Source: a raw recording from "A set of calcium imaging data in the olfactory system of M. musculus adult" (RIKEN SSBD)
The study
Two-photon GCaMP imaging of sensory neurons, their terminals in glomeruli, and mitral/tufted cells in living mice, comparing activity during nasal airflow (natural breathing, artificial sniffing or continuous flow) and during odors at several dilutions.

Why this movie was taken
One of many recordings, not chosen for its content; it may be uneventful. Tracheotomized mouse, GCaMP3 in mitral/tufted cells (dendrites in glomeruli, inferred). Odor: guaiacol 1:1000 (inferred from file label) for 12 s; onset about 55 s is inferred from other sampled trials, not recorded. Artificial sniffing, one cycle per 0.6 s (inferred), about six frames. Both panels show the same 493 x 24 um strip, 0.66 um per pixel. Top: fluorescence (gray). Bottom: dF/F against the mean of 48-53 s: black no change, red +30%, yellow +80%, white +150% or more, blue -25%, cyan -50%. 265 frames, 0.105 s apart, each the mean of 3 scans, from 48.0 to 75.8 s of 81 s. Blurred; detector offset not subtracted; no motion or bleaching correction, so tissue shifts can mimic signal changes. No structure is labelled.

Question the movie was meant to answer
Does fluorescence in this strip change with the odor or the sniff cycle, and if so where, when and in which direction?

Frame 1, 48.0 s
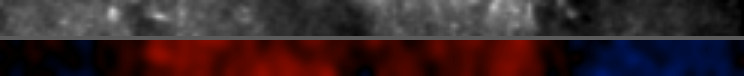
Mitral and tufted cells, the output neurons of the olfactory bulb, each send an apical dendrite into a glomerulus, where it branches into a tuft. There it receives glutamate from axons of sensory neurons that share one odorant receptor, while periglomerular and short-axon cells supply inhibition. Spikes and synaptic input let calcium into the tuft, and GCaMP3 reports this as brighter fluorescence; its slow decay smooths fast events. In other work, airflow alone can drive these cells, partly because sensory neurons respond to mechanical force (PMC13116878), so sniffing can pace the bulb without odor. Here a pump sets the sniff at about one cycle per 0.6 s, and guaiacol should come near 55 s, testing whether odor adds to, suppresses or reshapes that rhythm.

Now, before the expected odor, the tufts are not at a flat rest. Two neighbouring stretches of brighter neuropil, about 140 and 115 µm long and so probably one or two glomeruli each (median effective diameter is about 78 µm, PMC12686850), sit roughly 10-15% above their own pre-odor mean, with a dim, little-changed gap between them. The dim tissue at one end lies about 5% below its mean. This probably catches the two stretches near a calcium peak driven by airflow, but a single frame cannot separate that from slower spontaneous activity or tissue movement.

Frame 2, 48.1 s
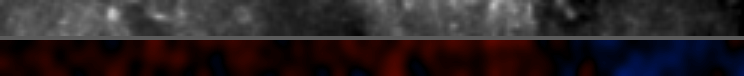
The mitral/tufted tufts in the two raised stretches have lost part of their excess signal within a single frame. The first falls from about 12% above its pre-odor mean to about 3%. The second falls less, from about 9% to 5%, while neuropil at the near end, previously at its mean, rises about 3%. The dim far end stays below its mean.

Calcium falling between airflow-driven bursts is a plausible cause, since 0.1 s is about one sixth of the expected sniff cycle. The fall is large relative to the excess but takes less than a tenth of the total fluorescence, and GCaMP3 in beating heart cells decays in about 0.2 s (PMC4630588), so the indicator can follow it if enough of the signal depends on calcium. The strip hardly moves sideways, although a slight change of focus with each pump stroke remains possible. Only a repeat about every 0.6 s would support sniff locking, and even then pump-linked movement must be excluded.

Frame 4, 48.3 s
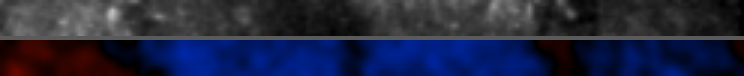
The mitral/tufted tufts in the two stretches continue to lose signal, from 3-5% above their pre-odor mean to about 12% below it, passing 5% below on the way. The drop is therefore a steady decline over about 0.3 s, half the expected sniff cycle. Being below the mean here need not signify inhibition: that mean averages over bursts, so these tufts could simply be in the trough between them.

The neuropil at the near end goes the other way, reaching about 6% above its mean, while the far end stays low. Such opposite changes rule out a uniform change in brightness and could reflect glomeruli active at different sniff phases; in other work, inhaling clean air sometimes lowers ongoing glutamate release in a glomerulus (PMC8059884). The landmarks barely shift sideways, so lateral movement is a poor explanation. A smooth fall over 0.3 s is compatible with GCaMP3 dimming after a calcium burst, though slight focal movement could contribute. A rebound near 48.6 s would favour a sniff-paced rhythm.

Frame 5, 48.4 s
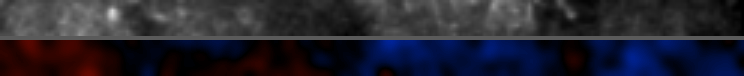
The mitral/tufted tufts in the first stretch are regaining signal, while those in the second have recovered only partly. The first climbs in one frame from about 12% below its pre-odor mean to near it, with patches a few percent above. The second recovers from about 12% to 7% below. The first stretch also lost its excess sooner at 48.1 s, so it leads in both fall and rise, as expected if two glomeruli follow the same rhythm at different phases. Sensory input arriving earlier, or different local inhibition, could produce that lag.

A rise this quick is easy for GCaMP3, which brightens faster on calcium binding than it dims on unbinding (about 60 against 220 ms in heart cells, PMC4630588). The recovery starts early enough to peak near 48.6 s, so it modestly supports sniff pacing. The near end stays about 6% up and the far end about 7% down. Focal movement that affects each region differently remains possible, and a full cycle has not yet been seen.

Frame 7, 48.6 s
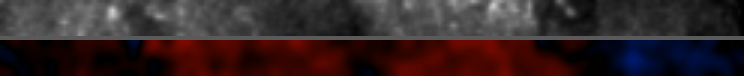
The mitral/tufted tufts in both stretches have completed one swing, returning to roughly 8-12% above their pre-odor mean after the trough near 48.3 s. Since 48.4 s almost all of the rise has come in one 0.1 s step, to 48.5 s; the first stretch then slips slightly while the second holds, which again fits a small lead by the first. Peak to peak is 0.5-0.6 s, close to the expected sniff, so an airflow-driven rhythm now looks more likely.

A sharp rise and brief plateau would fit a synchronized volley of sensory input, with spikes and glutamate receptors letting calcium into the tufts. The near end instead falls from about 6% above its mean to 2% above, so it still peaks out of step. The far end stays low, showing little of this rhythm. One cycle cannot establish locking, and pump-linked focal movement could share its period.

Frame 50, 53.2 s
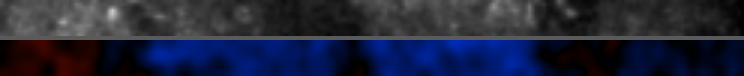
The mitral/tufted tufts in the two stretches are still following the same pre-odor rhythm, now caught in a trough about 10-11% below their mean. Over the preceding cycle they rose from a similar trough to peaks of about 9-12% and fell back, and the rhythm has kept a period of 0.60 s since 48 s. A stable period and amplitude over several seconds make airflow pacing more convincing, with no sign of odor recruitment yet.

The first stretch leads consistently, by about 40 ms averaged over the cycles, which is less than one frame. The change ends abruptly at the borders of each stretch while landmarks hardly move sideways, so a rigid tissue shift is unlikely and the repeated lag suggests glomeruli with different input timing or inhibition. The near end still runs almost exactly opposite, with about a third of the amplitude; focal movement could contribute there.

The far end has drifted from its earlier low level to near its mean, with a brief rise of about 10-15% near 51 s that probably reflects spontaneous activity, and only a weak rhythm.

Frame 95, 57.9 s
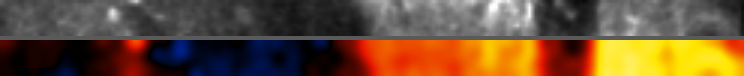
Guaiacol has probably arrived: mitral/tufted tufts in three regions switched on within about 0.1 s near 55.0 s, and now their responses are separating. The two stretches rose together at about 54.95 s and the far end one frame later. The second stretch reached about 100% above its pre-odor mean and the far end about 115% near 56.5 s. The first stretch was strongly but briefly excited, peaking near 70% at 55.5 s, then fell with each sniff and crossed its mean about 2.7 s after onset. Landmarks stay in place and the active regions end abruptly, so glomerulus-specific odor input explains this better than movement.

Such a fast collapse in one glomerulus beside lasting responses in others fits adapting sensory input; in other work, glutamate release onto these tufts can be highly adapting or maintained depending on glomerulus and concentration (PMC8059884). Local inhibition could add to it.

Now the first stretch lies about 3% below its mean. Its remaining ripple has lost its lead and peaks about 0.25 s after the second's. The second swings between about 50% and 85%, so odor adds to sniff pacing there. The far end holds at 80-90%, with a shallower ripple about 0.1 s behind the second. The near end has hardly responded. The 15% rise in the dark gap beside the second stretch may be scattered light.

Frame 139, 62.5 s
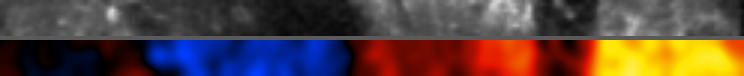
Guaiacol's effect has diverged further about 7.5 s after its onset: tufts in the first stretch are suppressed, the second has adapted, and the far end stays strongly active.

The first stretch has sunk gradually from just below its pre-odor mean to about 16% below it and stays there through the whole sniff, with a ripple of only about 1%. That is below its pre-odor trough of about 12%, so it has lost its airflow-driven bursts and probably some resting calcium too. Because this region was strongly excited first, adapted sensory neurons that no longer answer airflow are a likely cause. In other work, suppressed calcium in these tufts nearly always came with reduced glutamate input, giving little support to lateral inhibition (PMC8059884). Local inhibition or focal drift could still contribute, but the near end's steady average argues against general bleaching.

The second stretch now swings from about 10% to 33% above its mean, with the part bordering the dark gap higher, up to about 45%. Its sustained component has faded while sniff pacing keeps about its earlier amplitude, probably through sensory adaptation or growing inhibition. The far end still swings between about 60% and 77%, lagging the second by about 0.1 s, so its drive is prolonged but not steady.

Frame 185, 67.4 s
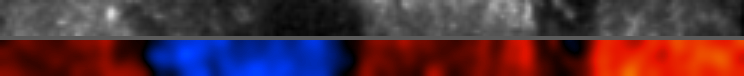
As the expected end of guaiacol near 67 s arrives, odor drive is leaving the far end while suppression of the first stretch persists. Far-end mitral/tufted tufts had adapted slowly, from swings of about 60-77% above their pre-odor mean to 50-65%. From about 67.1 s they step down out of rhythm, to 35% now, without the rebound that followed the second stretch on earlier sniffs. The step fits odor leaving, with GCaMP3 lagging, but valve timing is unrecorded.

The second stretch has lost most of its sustained calcium and swings from about 5% below its mean to 20-27% above, so airflow volleys still drive it; its latest peak is the larger one.

The first stretch stays about 18% below its mean, almost without rhythm. Since its neighbour still follows the sniff, airflow has not failed generally, and reduced receptor input or glomerulus-specific inhibition fits better. It has not weakened with the odor response.

The near end keeps its opposite-phase swing and has just risen to about 11% above its mean, beyond its usual peaks of about 8%, as the far end drops.

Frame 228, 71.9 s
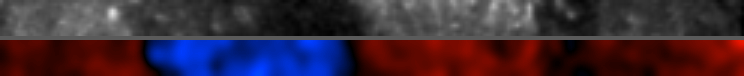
Odor offset set off a rebound in two regions while the far end's response drained away and the first stretch stayed suppressed. Just after the far-end step down, mitral/tufted tufts in the second stretch began to peak at nearly 50% above their pre-odor mean, at 67.8 and 68.4 s, with a larger sniff-paced swing than during late odor. The near end rose to about 20% above its mean. Both then faded. Disinhibition as odor-driven glomeruli quieted, or sensory neurons recovering as odor cleared, could produce this; in other work, glomeruli suppressed during odor can rebound after it ends (PMC13066794).

The second stretch now peaks at about 20-28% above its mean and dips to about 2% below. Far-end calcium has fallen from 35% to about 6-14%, consistent with fading receptor drive and calcium clearance. What remains swings nearly opposite to the second stretch, alongside the near end, rather than lagging slightly as at 62.5 s; shared focal movement or airflow input with different timing could explain it.

The first stretch stays about 19% below its mean with no measurable rhythm, although its landmarks remain visible. Movement shared across the tissue would have kept it pulsing, so its earlier rhythm was probably neural. Suppression has not eased as the far end quieted, which speaks against inhibition from there; depressed sensory input, longer-lasting local inhibition or lingering odor remain possible.

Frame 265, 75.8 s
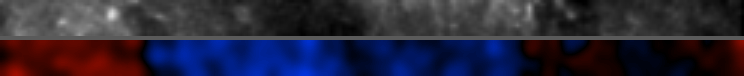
The suppressed first stretch is recovering its airflow rhythm about 8-9 s after guaiacol's expected end. Its mitral/tufted tufts, pinned about 19% below their pre-odor mean at 71.9 s, began to pulse again near 73 s. The swing has grown from about 3% to 13% per sniff, now rising from about -16% to -3% and falling back. They lead the second stretch by roughly 0.1 s, more than the 0.04 s before odor, so timing has not fully recovered. The swing is still about half its original size and centred 9% below the mean. A returning rhythm favours recovering sensory input or lifting inhibition over fixed focal drift or bleaching.

The second stretch now swings from about -12% to +9%, near its pre-odor range, so its post-odor excess has gone. That excess fades as its neighbour recovers; it may have helped sustain lateral inhibition, or clearing odor and sensory recovery could explain both.

The far end is back near its mean or slightly below. The near end keeps its opposite phase but still averages about 8% above its mean, so the offset change there outlasts the others; pump-linked focal movement could still contribute to its rhythm.

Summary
Mitral/tufted tufts collect sensory-axon input in glomeruli, where local inhibition shapes it; GCaMP3 reports the resulting calcium. Before odor (48-54.9 s), two stretches swung about ±11% every 0.60 s, as expected for airflow drive, with the first leading by about 0.04 s. The near end ran opposite and smaller, and the far end showed little rhythm.

At about 54.95 s both stretches switched on, and the far end followed one frame later. The first stretch peaked near 70% at 55.5 s but collapsed, crossed its mean near 57.7 s, and sank to 16-20% below it, losing its rhythm. The second peaked near 100% and adapted over about 8 s to an average near 10% while still pulsing. The far end peaked near 115% at 56.5 s and adapted to 50-65%.

From about 67.1 s the far end stepped down, then decayed over several seconds. At once the second stretch rebounded to peaks near 50% and the near end rose to about 20%; both then faded, the near end incompletely. The first stretch stayed suppressed and began pulsing again near 73 s, partly recovered by 75.8 s. Percentages are understated because the detector offset was not subtracted.

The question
Largely answered. Fluorescence changes with the expected odor period: up in three regions at 54.95-55.06 s, lasting about 12 s at the far end, fading in the second stretch, and reversing into suppression in the first from about 57.7 s. Offset adds a rebound in the second stretch and near end from 67.4-67.8 s. Three other guaiacol trials repeat the onset, the brief excitation then suppression, and the near-end rise; the second stretch's rebound is clear in two and weak in the one with the shallowest suppression.

A 0.60 s rhythm runs throughout. Responses begin at nearly the same phase of it in all four trials, although onsets fall at about 55.0 or 55.6 s, one cycle apart. The rhythm vanishes from the first stretch while continuing next door, so it is not mainly tissue movement. Sniff locking is therefore probable, but no pump signal is shown. The near end's opposite-phase swing could include focal movement. No valve record or blank trial proves that guaiacol itself, rather than the valve, caused the responses.

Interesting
1. The first glomerular stretch is excited, then suppressed for about 15 s, well beyond odor offset, and loses its airflow response. Exhausted or adapted sensory neurons would explain both losses, since the same axons carry odor and airflow input. In other work, tuft suppression usually follows reduced glutamate (PMC8059884), and habituation to 30 s of odor was traced to the periphery (PMC4585128). I am confident of the pattern, not its cause. Image sensory terminals in the same glomerulus, then block GABA receptors locally.

2. Odor offset raises activity in the second stretch and near end as the far end quiets. This could be release from inhibition or recovery of adapted input; rebound after odor is known in mouse glomeruli (PMC13066794). Confidence in the events is high, in the mechanism low. Vary odor duration, and compare with a blank valve switch to exclude an airflow or pressure change.

3. Sniff timing shifts with odor. The first stretch leads the second by about 0.04 s before odor, loses that order during it, and leads by about 0.1 s on recovery; the far end trails the second by about 0.1 s throughout odor. Confidence is moderate, because lags are near one frame. Average many cycles aligned to recorded pump pressure, with a calcium-insensitive marker to measure movement.

